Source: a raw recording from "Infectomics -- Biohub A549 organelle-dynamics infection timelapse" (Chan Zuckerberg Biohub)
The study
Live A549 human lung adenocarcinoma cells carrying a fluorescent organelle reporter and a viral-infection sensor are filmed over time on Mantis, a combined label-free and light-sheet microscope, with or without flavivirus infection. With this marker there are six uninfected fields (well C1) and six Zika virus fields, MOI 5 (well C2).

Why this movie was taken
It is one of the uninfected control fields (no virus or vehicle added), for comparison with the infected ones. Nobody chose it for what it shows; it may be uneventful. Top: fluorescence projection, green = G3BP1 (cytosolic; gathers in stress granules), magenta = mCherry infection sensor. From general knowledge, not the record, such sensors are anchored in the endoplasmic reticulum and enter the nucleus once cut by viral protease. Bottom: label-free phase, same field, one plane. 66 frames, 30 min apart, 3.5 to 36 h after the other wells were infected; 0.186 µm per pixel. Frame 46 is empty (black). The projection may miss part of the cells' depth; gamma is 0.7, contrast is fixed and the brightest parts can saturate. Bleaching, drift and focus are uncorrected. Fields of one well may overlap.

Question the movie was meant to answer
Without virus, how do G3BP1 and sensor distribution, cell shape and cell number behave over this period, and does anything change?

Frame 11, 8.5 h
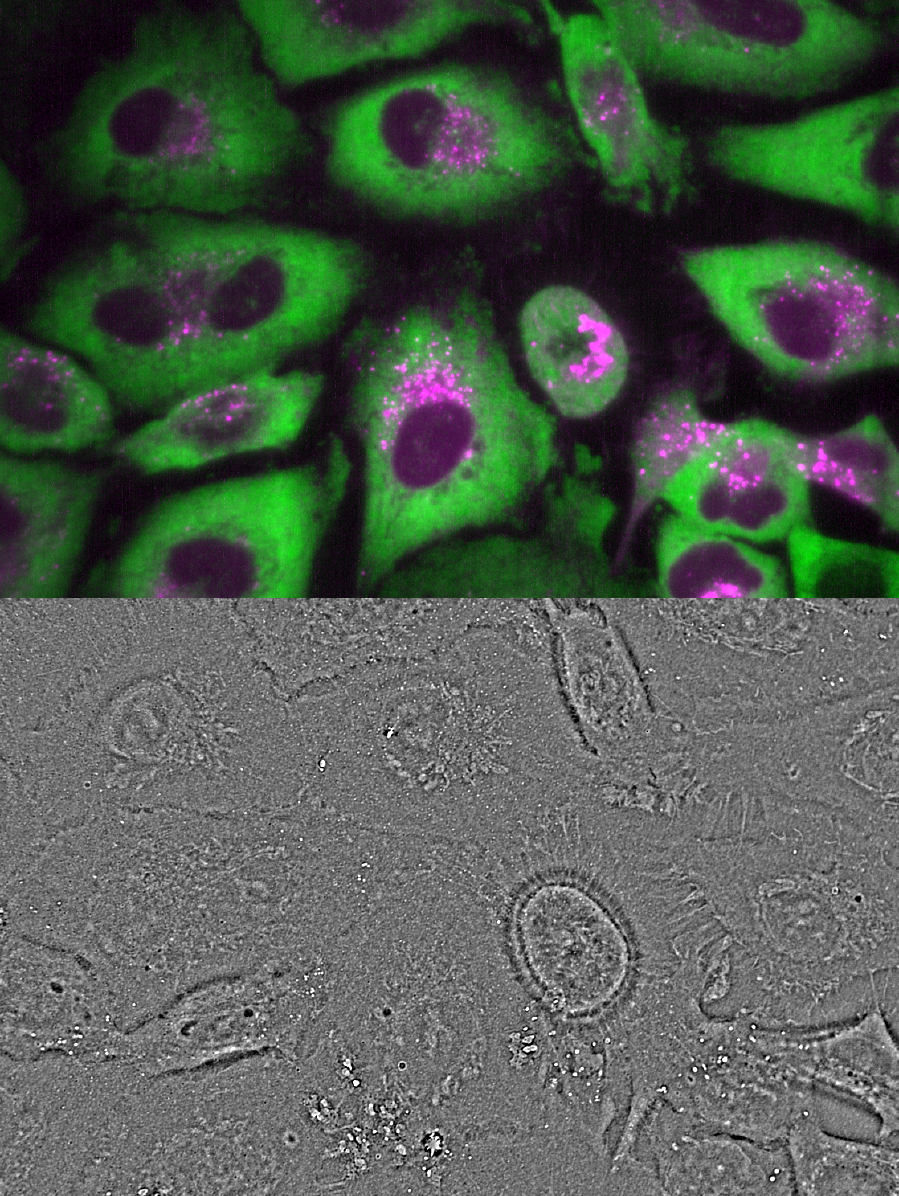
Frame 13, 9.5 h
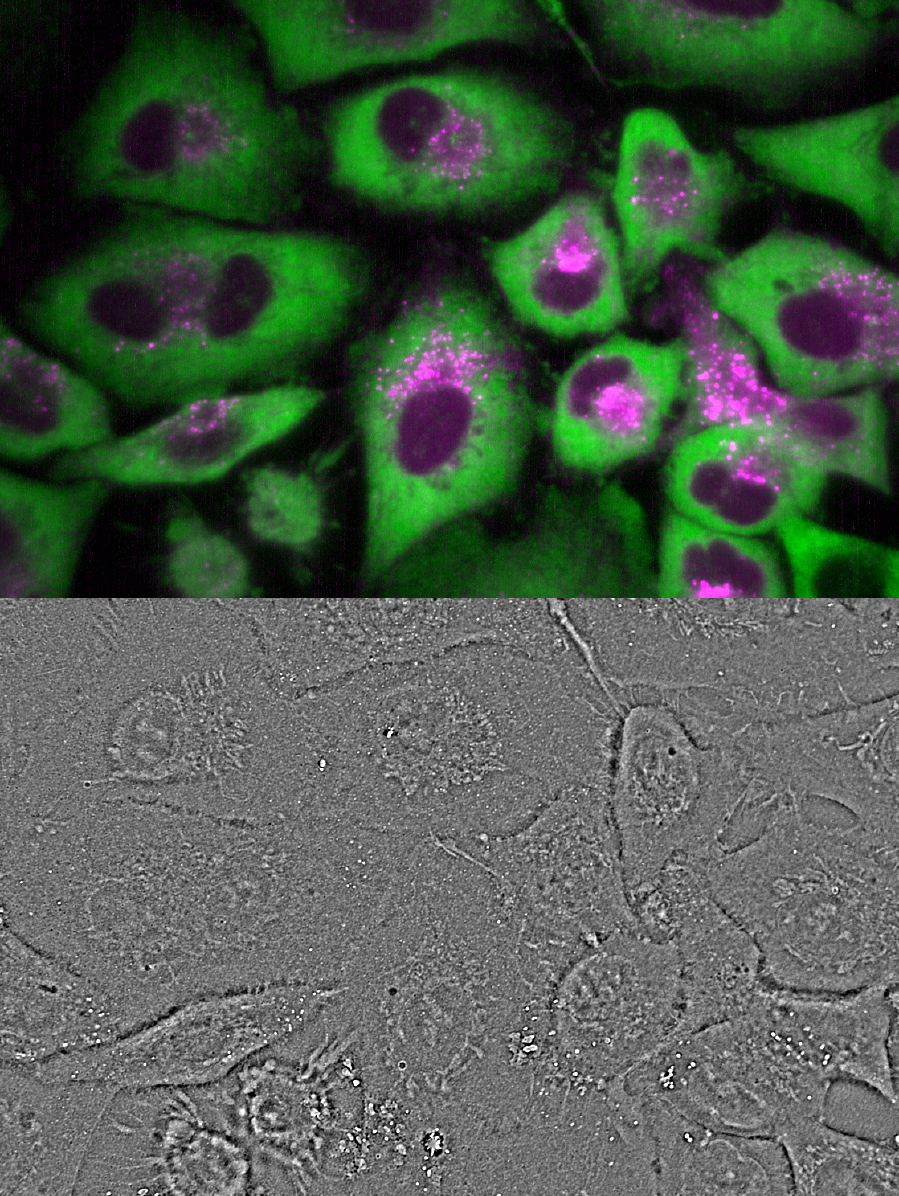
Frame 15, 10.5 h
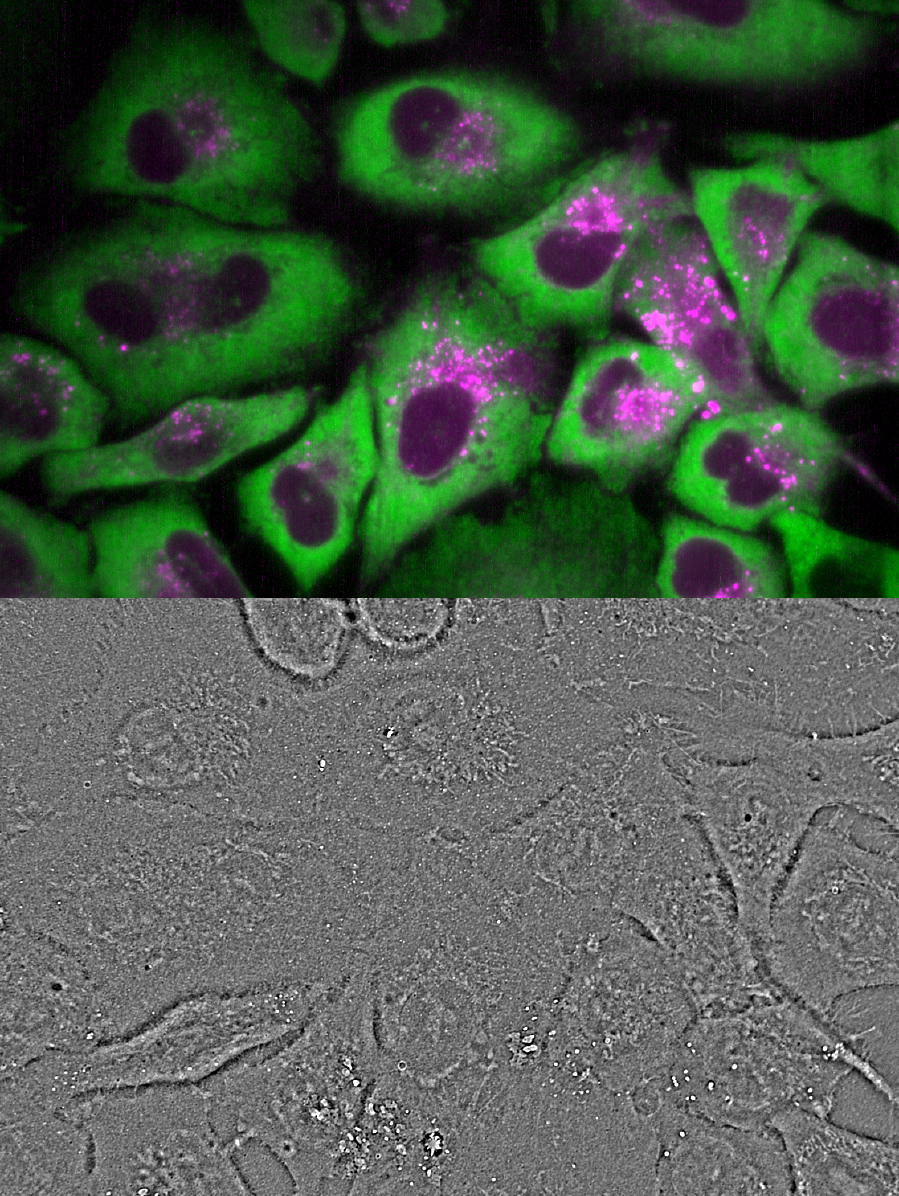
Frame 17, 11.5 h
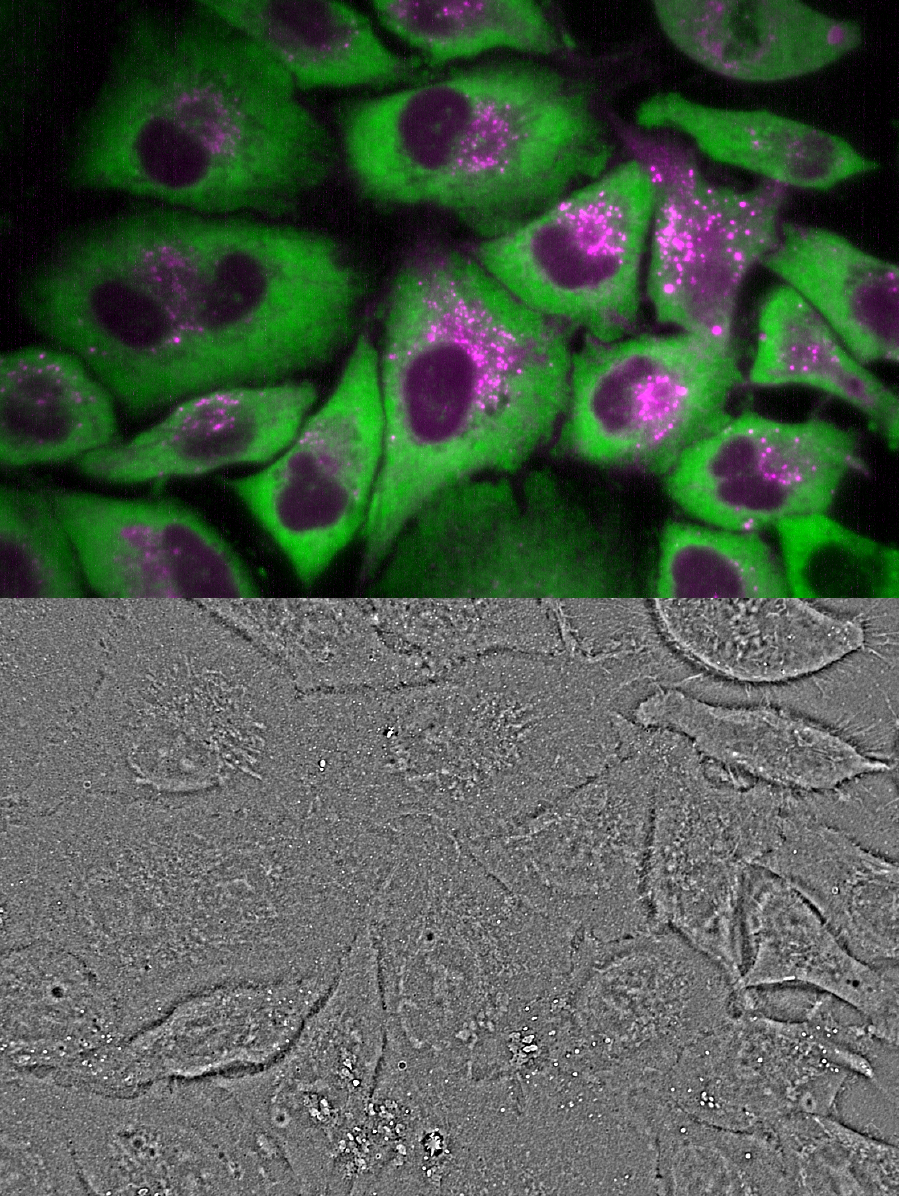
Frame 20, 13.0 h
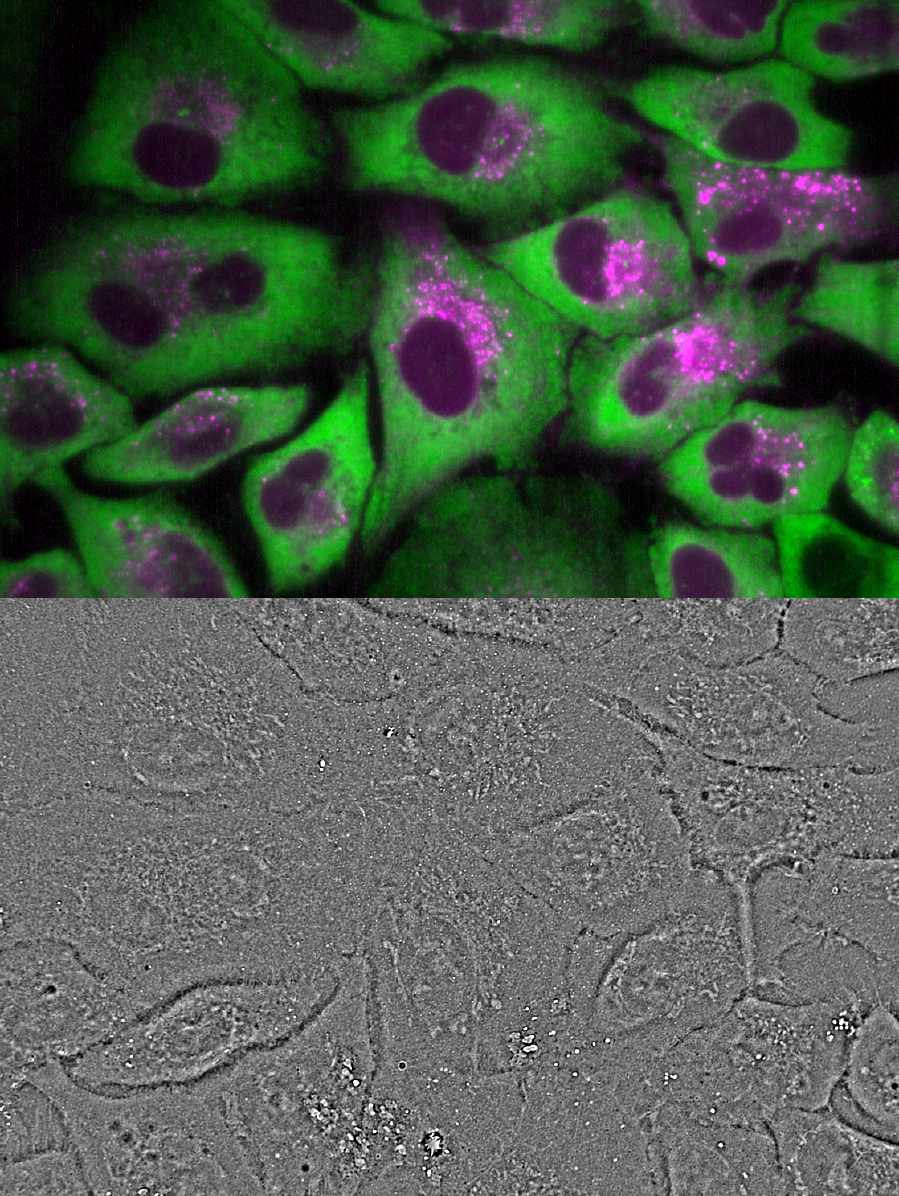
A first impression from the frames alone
The two neighbours that round together at 35.5 h are sisters, still in step one full cell cycle after birth. My notes called these only neighbouring cells. Followed through the sheets, the two daughters of the 8.5 h mitosis stay beside each other at 10.5, 13, 18, 21, 26.5, 30 and 33.5 h. They are the same two cells that both have nuclear outlines at 35.0 h and are both rounded with chromosome zones at 35.5 h. Mother-to-daughter interval is about 27 h, and the sisters differ by no more than about one frame. They stayed in step although they moved, polarised and held their puncta differently. Correlated sister cycle times are known in other cell lines, so the probable cause is shared inherited state such as size, CDK activity or mitogen memory. Local contact signals and chance are alternatives. By 36.0 h the lower pair had flattened further, so synchrony is not exact.

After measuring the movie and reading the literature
Two sister cells divide together 27 hours later
Two sister lung cancer cells divided again within about half an hour of each other, 27 hours after their birth, but only 2 of the 4 sister pairs that could be judged did this and 2 came apart by hours, so it is an example of the already known partial similarity of sister cells.

The decisive test is inconclusive: in five uninfected fields of one well, 2 of 4 informative sister pairs divided within a frame of each other and 2 of 4 came apart by hours, not significantly better than random re-pairing (P = 0.086; 0.14 with a fifth, censored pair). The cause of the synchrony is untested.

The event itself is real. In this uninfected A549 field a cell rounds at 8.5 h and splits at 9.0 h. Its daughters remain neighbours, each followed by eye. A patch-matching track never moves more than 21 px in a step while the nuclei stay at least 123 px apart, after a first tracker had failed on the upper cell. Both nuclei are still enclosed at 35.0 h, both cells are round with a chromosome zone at 35.5 h, and both have split at 36.0 h. The one-plane phase channel shows the same, so the projection did not create it, and no frames are duplicated. Each cycle lasted 27.0 h. The lower pair is flatter at 36.0 h, so the lower cell led by less than about a frame.

Other sister pairs tell both ways. In field 000000 one pair born at frame 3 was in metaphase together at frame 52, 25.0 h. In the same field, a sister born at frame 10 divided by frame 58 while the other had not by frame 66. In the main movie the cell beside the featured pair, born at frame 8, divided at frame 62, also after 27.0 h, while its sister, cut by the lower edge, had not by frame 66. A fifth pair, in field 002001, is cut off by the end of the movie.

Completed cycles are tightly grouped (8 cells, mean 25.5 h, SD 1.4 h), and 5 of 47 non-sister comparisons agree as closely; two of these are the featured sisters with their neighbour. The featured pair was chosen for its synchrony, timings were read by eye at 30-min steps, and the fields may overlap.

The record has no paper. The nearest opened result is a sister correlation of 0.73 over 80 pairs in a colon cancer line, with proximity rejected as the driver of shared fate (PMC6299096). Similar sister cycles across many cell types, with inherited size and speed as the proposed basis, are set out in PMC7018508. A549 sisters are correlated in fate under a toxin (PMC6039982). I put shared inheritance at about 65%, mostly on that literature, coincidence alone at about 30%, and local signals at about 5%. Only the example is new.

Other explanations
1) Chance within a narrow spread of cycle lengths, about 30% as sole cause. FOR: the 8 completed cycles have mean 25.5 h, SD 1.4 h; 5 of 47 (11%) non-sister comparisons agree within one frame; the neighbouring cell also took 27.0 h; the pair was picked because it was synchronous. AGAINST: a second equally tight sister pair in another field. 2) Local contact or neighbourhood signal, about 5%. FOR: the sisters stay neighbours throughout (separation at least 123 px, about 23 µm, between nuclei). In field 000000 another cell of unknown relation is rounded in the same frame 52 as the in-step sisters. AGAINST: the adjacent cell in the main movie divided 2 h earlier; proximity did not account for shared fates in PMC6299096 (cisplatin setting). No local-signal test was run. 3) Identity swap: excluded by inspection and track, under 2%. 4) Repeated frames, projection: excluded. 5) Window bias: only cycles that end before 36 h count as complete, which favours pairs of similar short cycles; PMC7018508 simulates this kind of bias. The re-pairing test kept censored cells but does not fully correct for it.

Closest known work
Nearest, opened: PMC6299096 (passages), sister intermitotic times in a colon cancer line before cisplatin, rho 0.73 for 80 pairs; proximity rejected as cause of shared fate. Same phenomenon, other cell line, far larger sample. PMC7018508 (opened, passages): says many cell types show similar cycle lengths in sisters, possibly by inherited regulators; models size and cycle speed as inherited; includes censoring bias and random-pair controls. PMC6039982 (opened): A549 pedigree trees under yessotoxin; sisters correlate in death mode and subtree size, with joint distributions for maximum velocity and life spans of dying sisters; same cell line, toxin-treated, and no untreated sister interdivision correlation in the passages read. Not opened, abstracts only: PMC9822260 and PMC12271079, PMC6303304. What is left as new: only that the example is untreated A549 on this microscope.

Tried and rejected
First tracker failed on the upper cell; replaced by patch matching, which re-centres on the dark nucleus and was checked by eye. Identity swap looked for and not found. Sister-versus-random re-pairing run, not significant. A test against cells born at the same time and adjacent was not possible beyond one neighbour. Pairs where neither divided were left out of the test. Among them, a pair in the lower left of field 000000 born at frame 16 was still undivided at frame 61, the last frame viewed for it, and a pair in field 001001 born at frame 5 showed no division that I could see, but I did not track it closely. A main-movie cell born at frame 13 stayed undivided to 66 (over 26.5 h) with its sister cut by the lower edge. A field 000000 cell born at frame 12 divided at 59 (23.5 h), its sister lost at the edge. Pairs born after frame 16 are too late to complete. Division times were read by eye, by one observer, not blinded. S-phase entry and mediators: no reporter. Infected fields not used, because infection could change division.

